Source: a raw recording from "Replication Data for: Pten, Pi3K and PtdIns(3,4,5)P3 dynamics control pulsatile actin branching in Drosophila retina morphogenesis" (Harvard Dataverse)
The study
The authors film living Drosophila retinas (pupal is inferred; exact age not recorded) by confocal microscopy. They compare wild-type eyes with pten3, Pi3K21B and Rac1 Rac2 mutant eyes, Rac1 overexpression and Pi3K-CAAX clones, using reporters of junctions, F-actin, myosin II, Abi, PIP3, Rac1, Pi3K and Pten. In general, an ommatidium shows four cone cells inside two primary pigment cells, surrounded by lattice cells and bristles.

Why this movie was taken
It is one of several F-actin recordings collected to compare genotypes. The eye is mutant for Rac1 and Rac2 (EGUF method). Grey is Utrophin::GFP, which reports F-actin. Single panel, ommatidia seen face-on. 60 frames, 60 s apart, 0 to 59 min (acquisition frames 1-60); 0.106 µm per pixel before downscaling. No stimulus is recorded. Stacks were z-aligned, Gaussian-smoothed and z-projected, so depth is lost and fine detail softened. The eye is curved and the slab thin: dark edges, a changing visible area or overall fading can reflect focus drift or bleaching, and sudden whole-field jumps stage, focus or animal movement. Brightness is not comparable between movies.

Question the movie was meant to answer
In an eye mutant for Rac1 and Rac2, where is F-actin found, and does its level or distribution change over about an hour?

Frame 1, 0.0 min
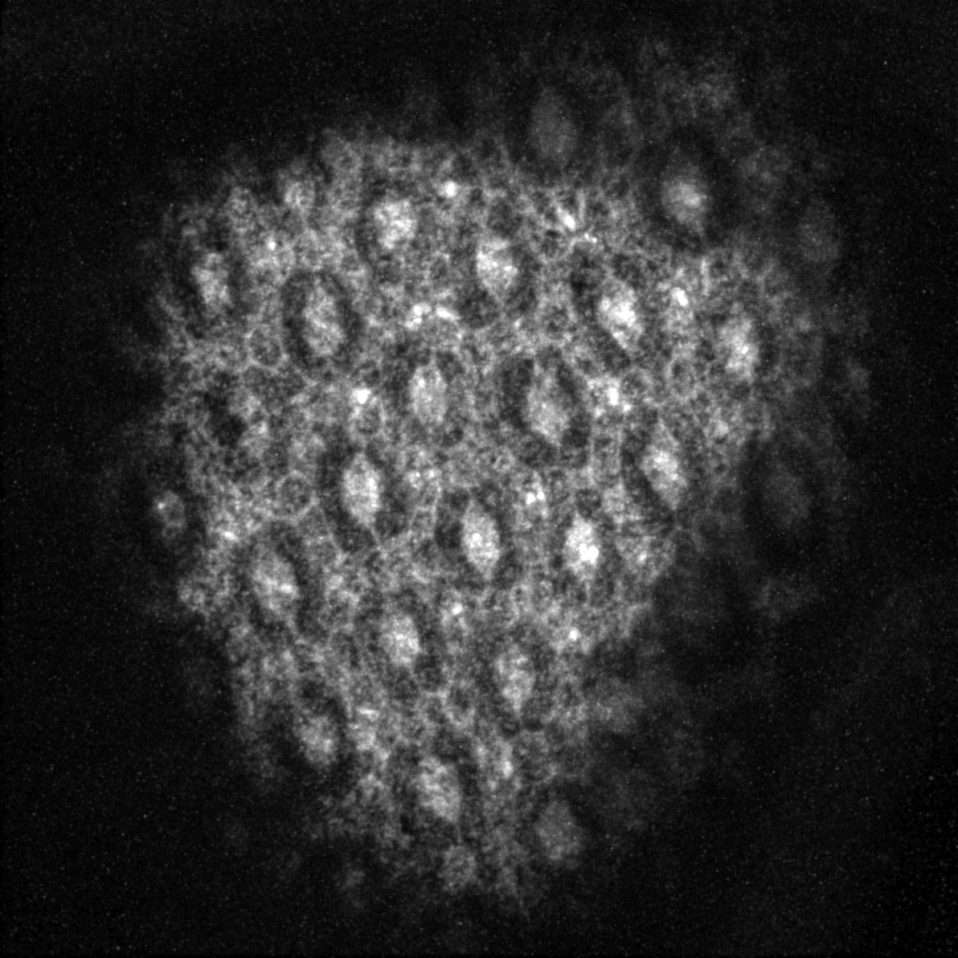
The developing fly retina is an epithelium of repeating ommatidia. In each unit, four cone cells normally sit inside two primary pigment cells, and lattice cells and bristle groups fill the spaces between units. Actomyosin at junctions and across apical surfaces shapes these cells. In other systems Rac GTPases activate the SCAR/WAVE complex, which includes Abi, to drive Arp2/3-dependent branched actin assembly and protrusion. This eye lacks Rac1 and Rac2, so the movie asks where Utrophin::GFP still finds F-actin and whether that changes over an hour; the related GTPase Mtl could supply some remaining activity.

At the start, the mutant eye still has ample F-actin and a recognisable array of ommatidia. F-actin is concentrated in an elongated core in each unit, probably the cone-cell cluster, though projection could add signal from underlying photoreceptors. Many cores lie within F-actin-poor zones, probably the primary pigment cells, some of which look narrow or incomplete. Between them, small lattice cells form a crowded mesh, often several cells wide, with F-actin outlining polygonal borders and filling some apical surfaces. Compact bright foci there may be bristle-group cells or local actin accumulations. The crowding could reflect a young stage or defective patterning. The dim margin follows eye curvature, so it does not indicate actin loss.

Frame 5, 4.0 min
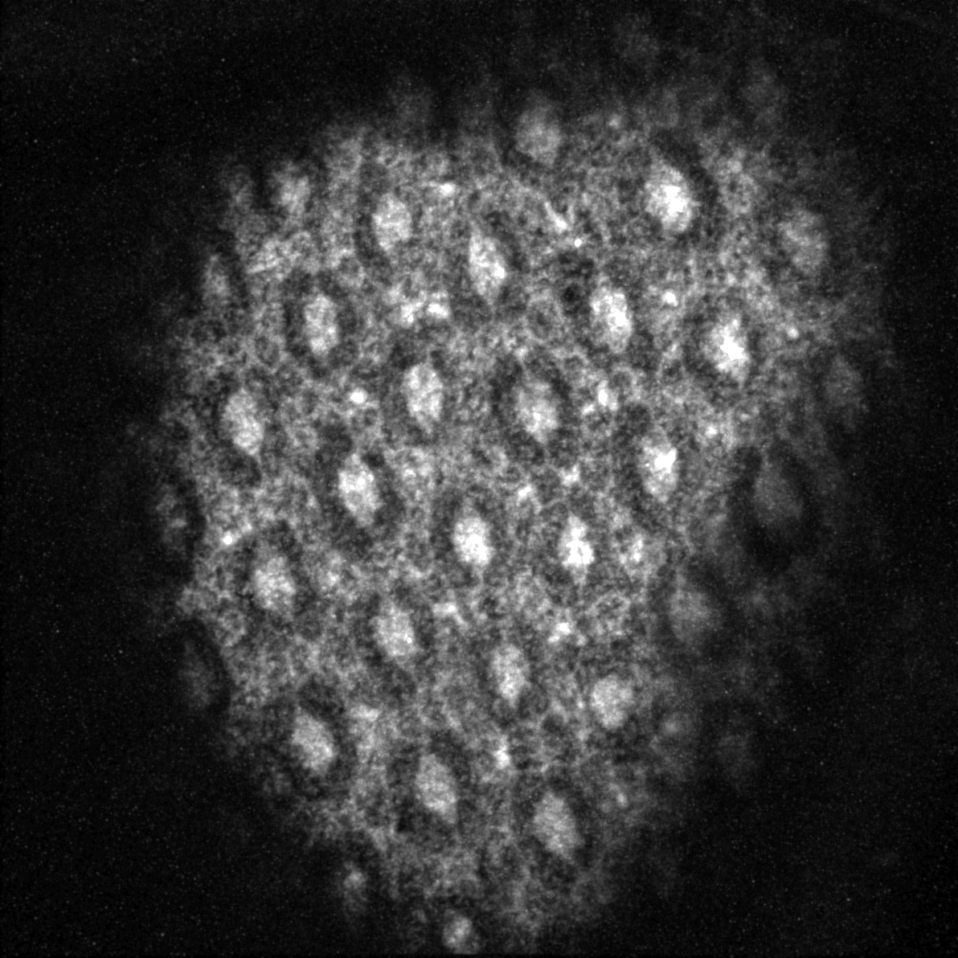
F-actin signal in the ommatidial cores rises over these four minutes while the array keeps its organisation. In central units that were already well lit, cores brighten by about a sixth and the surrounding lattice by about 7%; neighbouring units hold their places, and no cell rearrangement is evident. The pigment-cell zones around the cores remain poor in F-actin. Lattice borders lose definition, and units at the eye's edge come into view, some brightening several-fold. Because these changes occur together on a curved tissue, the optical slab has probably moved deeper and now includes more of each core, so they are weak evidence for new actin assembly. One unit near the edge that first seemed to lack a clear core now shows one, so some of the incompleteness I noted earlier was probably sampling depth.

Several bright interommatidial foci persist at the same sites, while the fainter mesh between them changes from minute to minute. Their persistence suits stable actin structures, possibly in bristle groups, better than brief pulses. The mesh may reflect apical actin turnover without Rac1 and Rac2, but depth changes and noise could also contribute.

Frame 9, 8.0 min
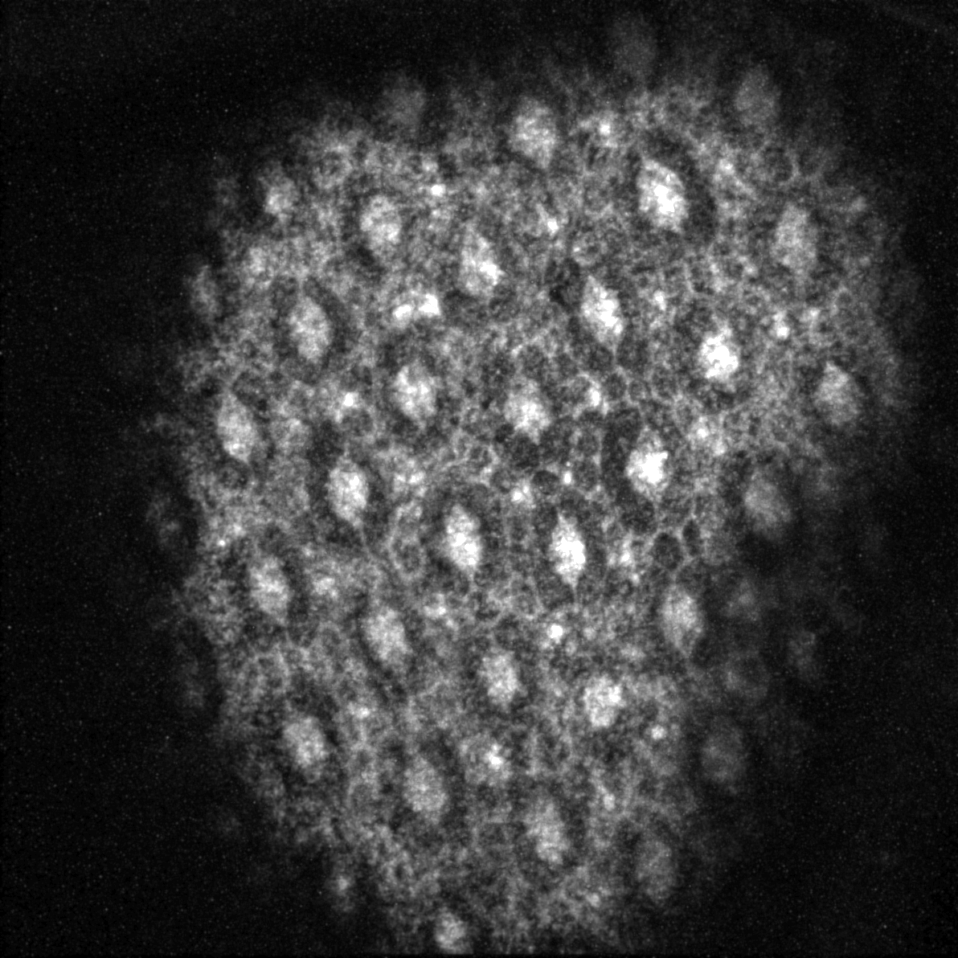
Lattice cells in the central and right-central eye now show clear F-actin outlines around darker interiors, emerging from about 6 min and spreading by 8 min. Cortical F-actin therefore still lines these borders without Rac1 and Rac2. Units at the eye's margin come into view over the same minutes, so the slab has probably moved deeper on the dome, below the apical surfaces whose actin gave the earlier mesh. A real loss of medial-apical actin could look similar, but would not explain the newly visible edge units.

Thin F-actin lines now run from the poles of several cores across the F-actin-poor zone. They are probably junctions where two primary pigment cells meet, which supports my identification of that zone. The cores remain F-actin-rich, several interommatidial foci keep their sites, and the units keep their neighbours through a slight overall drift. I see no convincing rearrangement or pulse of assembly.

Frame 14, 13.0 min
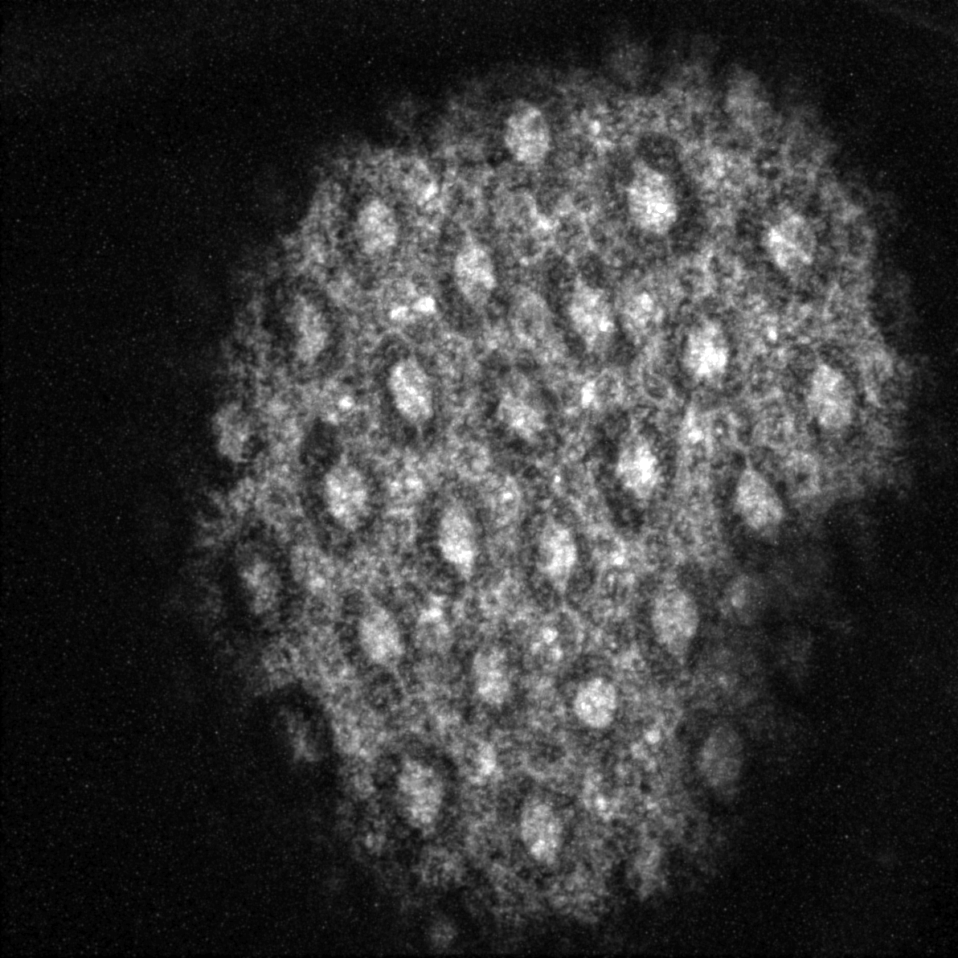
Lattice cells keep both F-actin pools, cortical and apical, without Rac1 and Rac2; what changes here is mostly which pool the slab samples. From 8 to 12 min the cortical outlines around dark interiors sharpen in the central eye, where bright points mark some borders, possibly cell vertices. Between 12 and 13 min, a fine mesh replaces those outlines across the centre, and several edge units fade or disappear in the same minute. Such an abrupt, coordinated switch fits the slab jumping back toward the apical surface, not a tissue-wide burst of actin assembly. It also supports my earlier reading that the apical mesh had gone out of the slab rather than disassembled.

Several interommatidial foci, including a prominent pair, remain at their sites through the jump, so they probably span some depth. At 13 min some rounded F-actin patches stand out between units, perhaps apical surfaces of bristle-group or lattice cells. Units keep their neighbours, with no convincing rearrangement.

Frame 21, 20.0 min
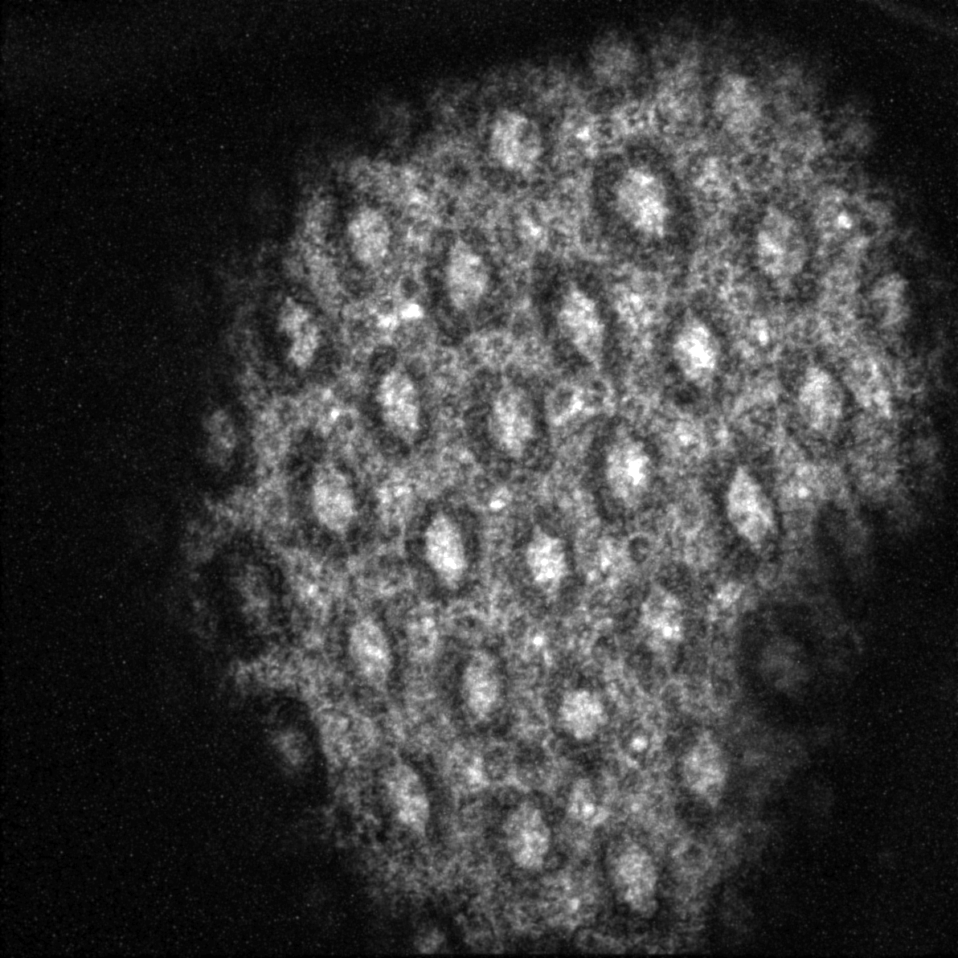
The retina keeps its two main F-actin domains, rich cores and poor pigment-cell zones, with no sign of a tissue-wide rise or loss over these seven minutes. The pigment-cell zones become more continuous around several central cores, most clearly from 16 to 18 min. One unit whose surround was patchy at 13 min now has a nearly complete ring. Edge units also emerge, so the slab is probably sinking gradually below the apical mesh again. This fits a sampling change better than primary pigment cells expanding or losing actin, and further weakens my early suggestion that some rings were incomplete.

Between units, small F-actin foci are less uniform in behaviour than the cores. The prominent pair persists, while others change shape: one rounded patch with several points reads as a single focus by 20 min, and another becomes elongated. Local actin remodelling is possible, but depth could do the same. One focus now sits inside a small dark ring with a thin outline, which suits a bristle group. Neighbour relations hold through a slight drift.

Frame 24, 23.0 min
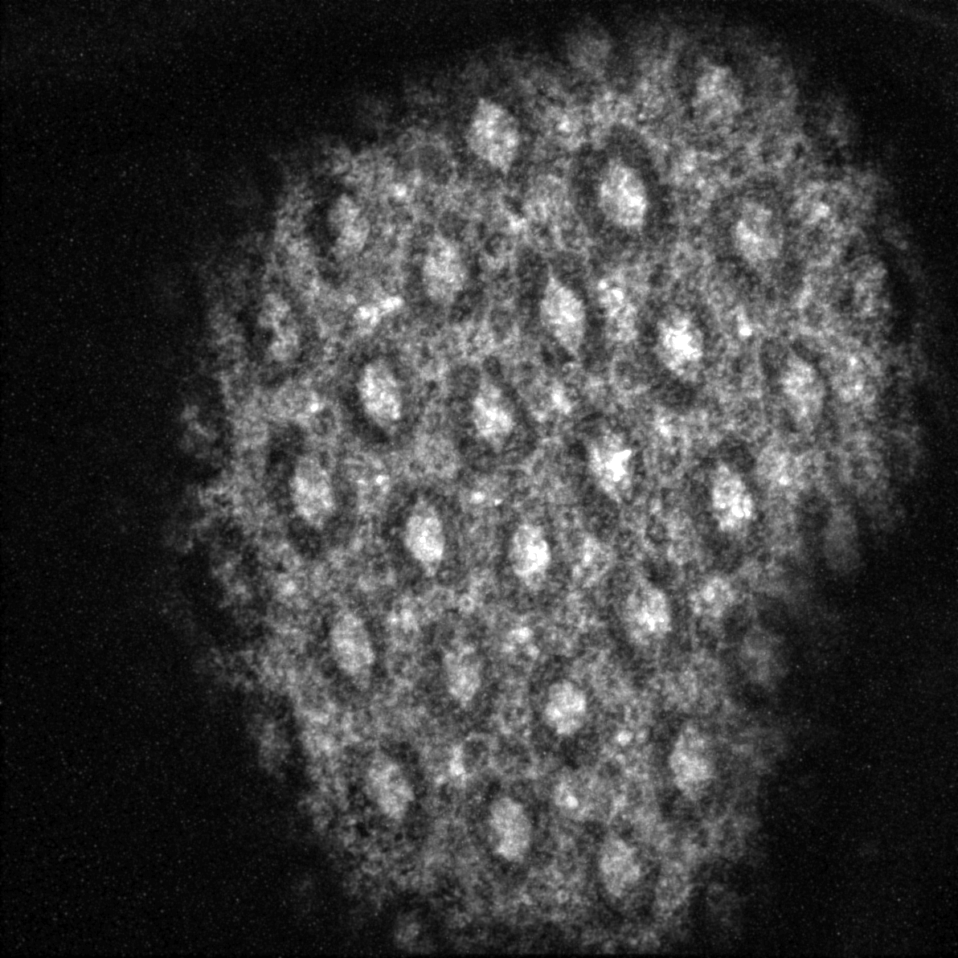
The F-actin layout holds for another three minutes: rich cores, poor pigment-cell zones and an actin-filled lattice all persist as the tissue drifts slightly together, with neighbours unchanged. Several left-margin units fade by 23 min while central rings stay clear, so tilt or a small focus change probably explains the margin better than local actin loss.

One central core shows that F-actin is not uniform within a unit. Its brightest part lies to one side in all four frames and looks more angular by 23 min. Some cone cells or their junctions may hold more actin there, though underlying photoreceptors could contribute to the projection.

The prominent interommatidial pair survives but changes from two compact spots to a more irregular, partly joined group. Nearby, an elongated focus becomes compact by 21 min, and a single focus has a second point beside it at 23 min. These asynchronous changes suit local actin remodelling without Rac1 and Rac2, but small depth shifts remain possible.

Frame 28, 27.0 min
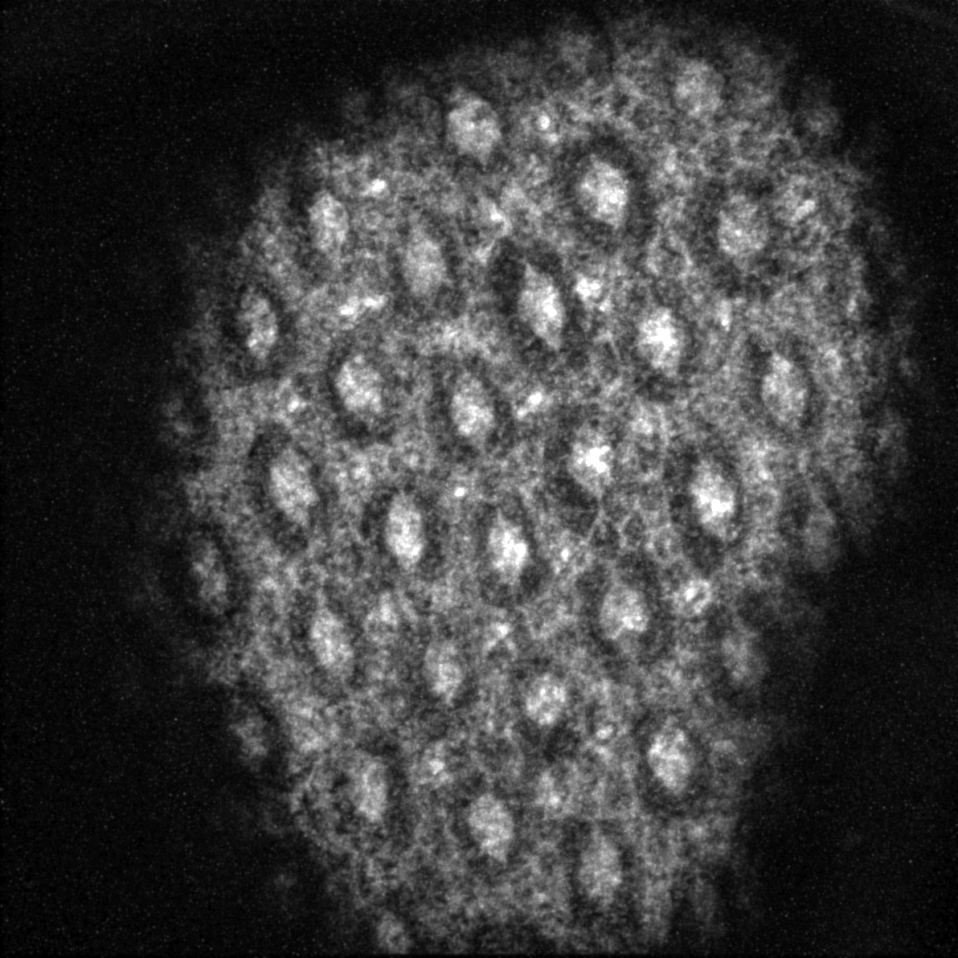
Lattice cells still hold cortical F-actin without Rac1 and Rac2: thin outlines around dark interiors emerge beside the core with the off-centre bright patch at 26 to 27 min, some meeting at vertices. Several left-margin ommatidia regain a core and dark surround, while one at the upper right fades, so a small tilt or depth change probably exposes these borders, rather than new cortical assembly.

The off-centre F-actin patch persists in its core, branched and then more compact, which fits a lasting difference among cone cells or their junctions, though deeper photoreceptors remain possible.

Interommatidial actin again varies site by site. One diffuse group becomes a short paired bar by 26 to 27 min, and a broad cluster of points condenses to a compact focus, while the prominent bar persists. Local remodelling or sampling depth could explain this. The second point I noted at 23 min comes and goes, so it was not good evidence for remodelling. Neighbour relations hold through a shared drift.

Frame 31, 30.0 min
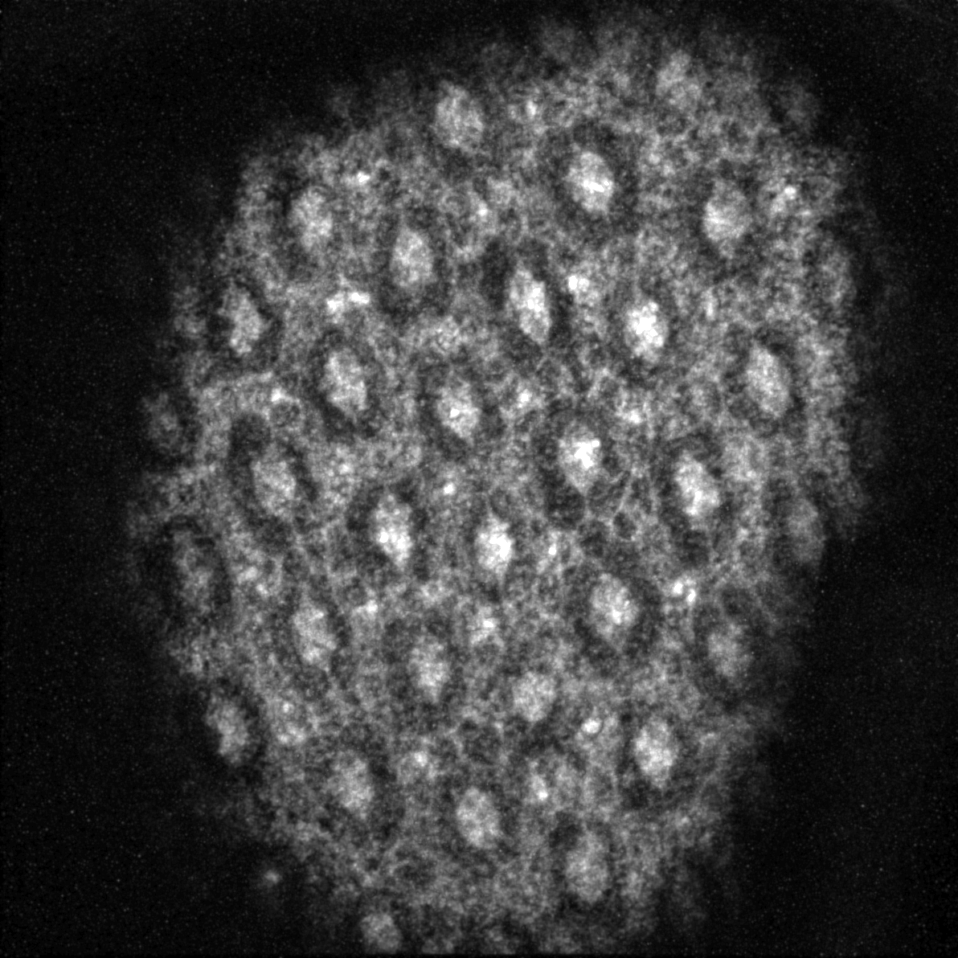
The eye keeps its F-actin layout, with more cortical actin coming into view. Beside the core with the off-centre patch, lattice-cell outlines persist through all four frames, so they are stable borders and not flicker. By 29 to 30 min a rounded, actin-poor profile with a thin rim sits at that core's pole. It could be a lattice cell or a lobe of a primary pigment cell cut lower down. Dark surrounds also become clearer around a right-hand unit and an edge unit at the lower right. A slightly deeper slab explains these shared changes better than new cortical assembly or pigment-cell growth.

The off-centre patch changes outline but stays, consistent with a lasting actin difference within that core. Between units, one elongated focus in the central eye shrinks to a fainter spot by 30 min while the prominent bar persists, again suggesting local turnover or depth. Neighbour relations hold through a shared drift.

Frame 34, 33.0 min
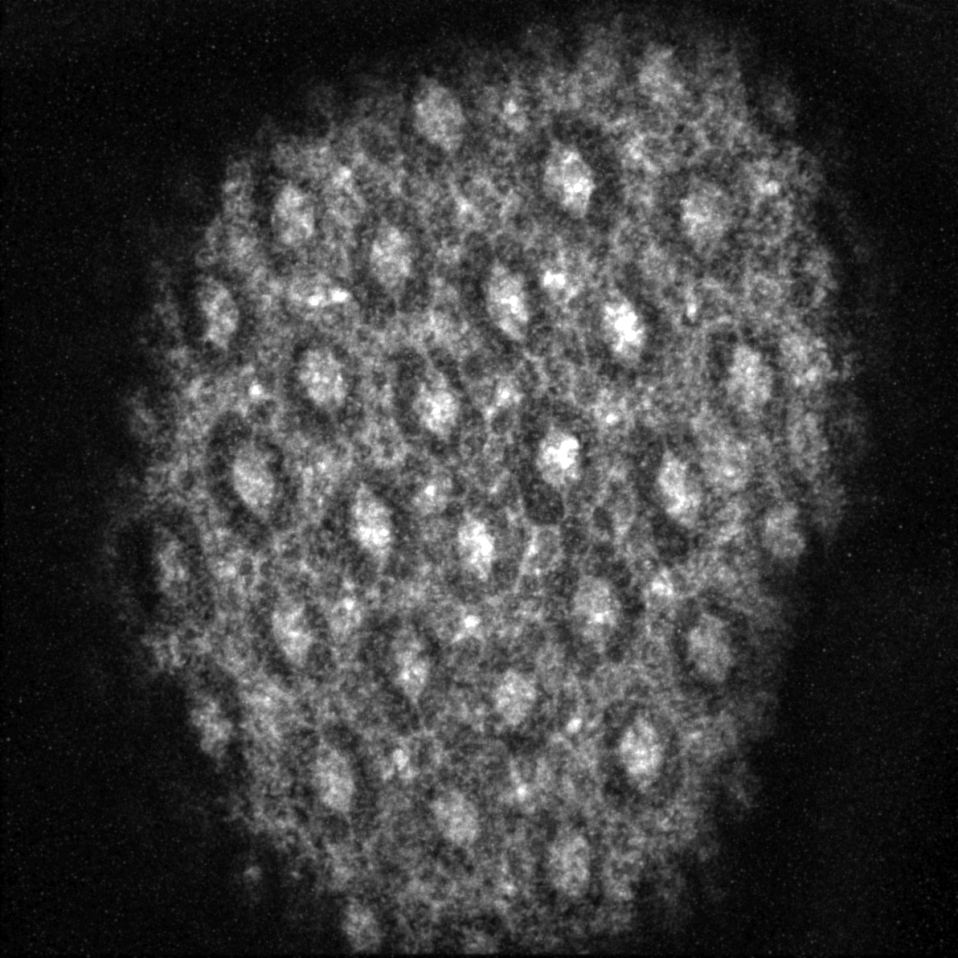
The pigment-cell zone around the core with the off-centre F-actin patch now reads as more continuous. The rounded, actin-poor profile at that core's pole enlarges from 31 min, and by 33 min it joins the dark zone along one side, bounded by a thin F-actin rim. Of the two options I gave at 30 min, a primary pigment cell lobe is therefore likelier than a lattice cell. Small lattice outlines also become clearer between this unit and its neighbours, so a local depth or tilt change probably exposes both, without requiring the cell to expand.

Interommatidial F-actin again varies by site. Beside one central core, a compact focus becomes branched at 32 to 33 min, and below the rimmed lobe a spot gives way to a short streak, perhaps actin along a lattice border. Local remodelling is possible, while the prominent bar and the off-centre patch persist. The tissue shifts together by 33 min, with neighbours unchanged and no tissue-wide F-actin change.

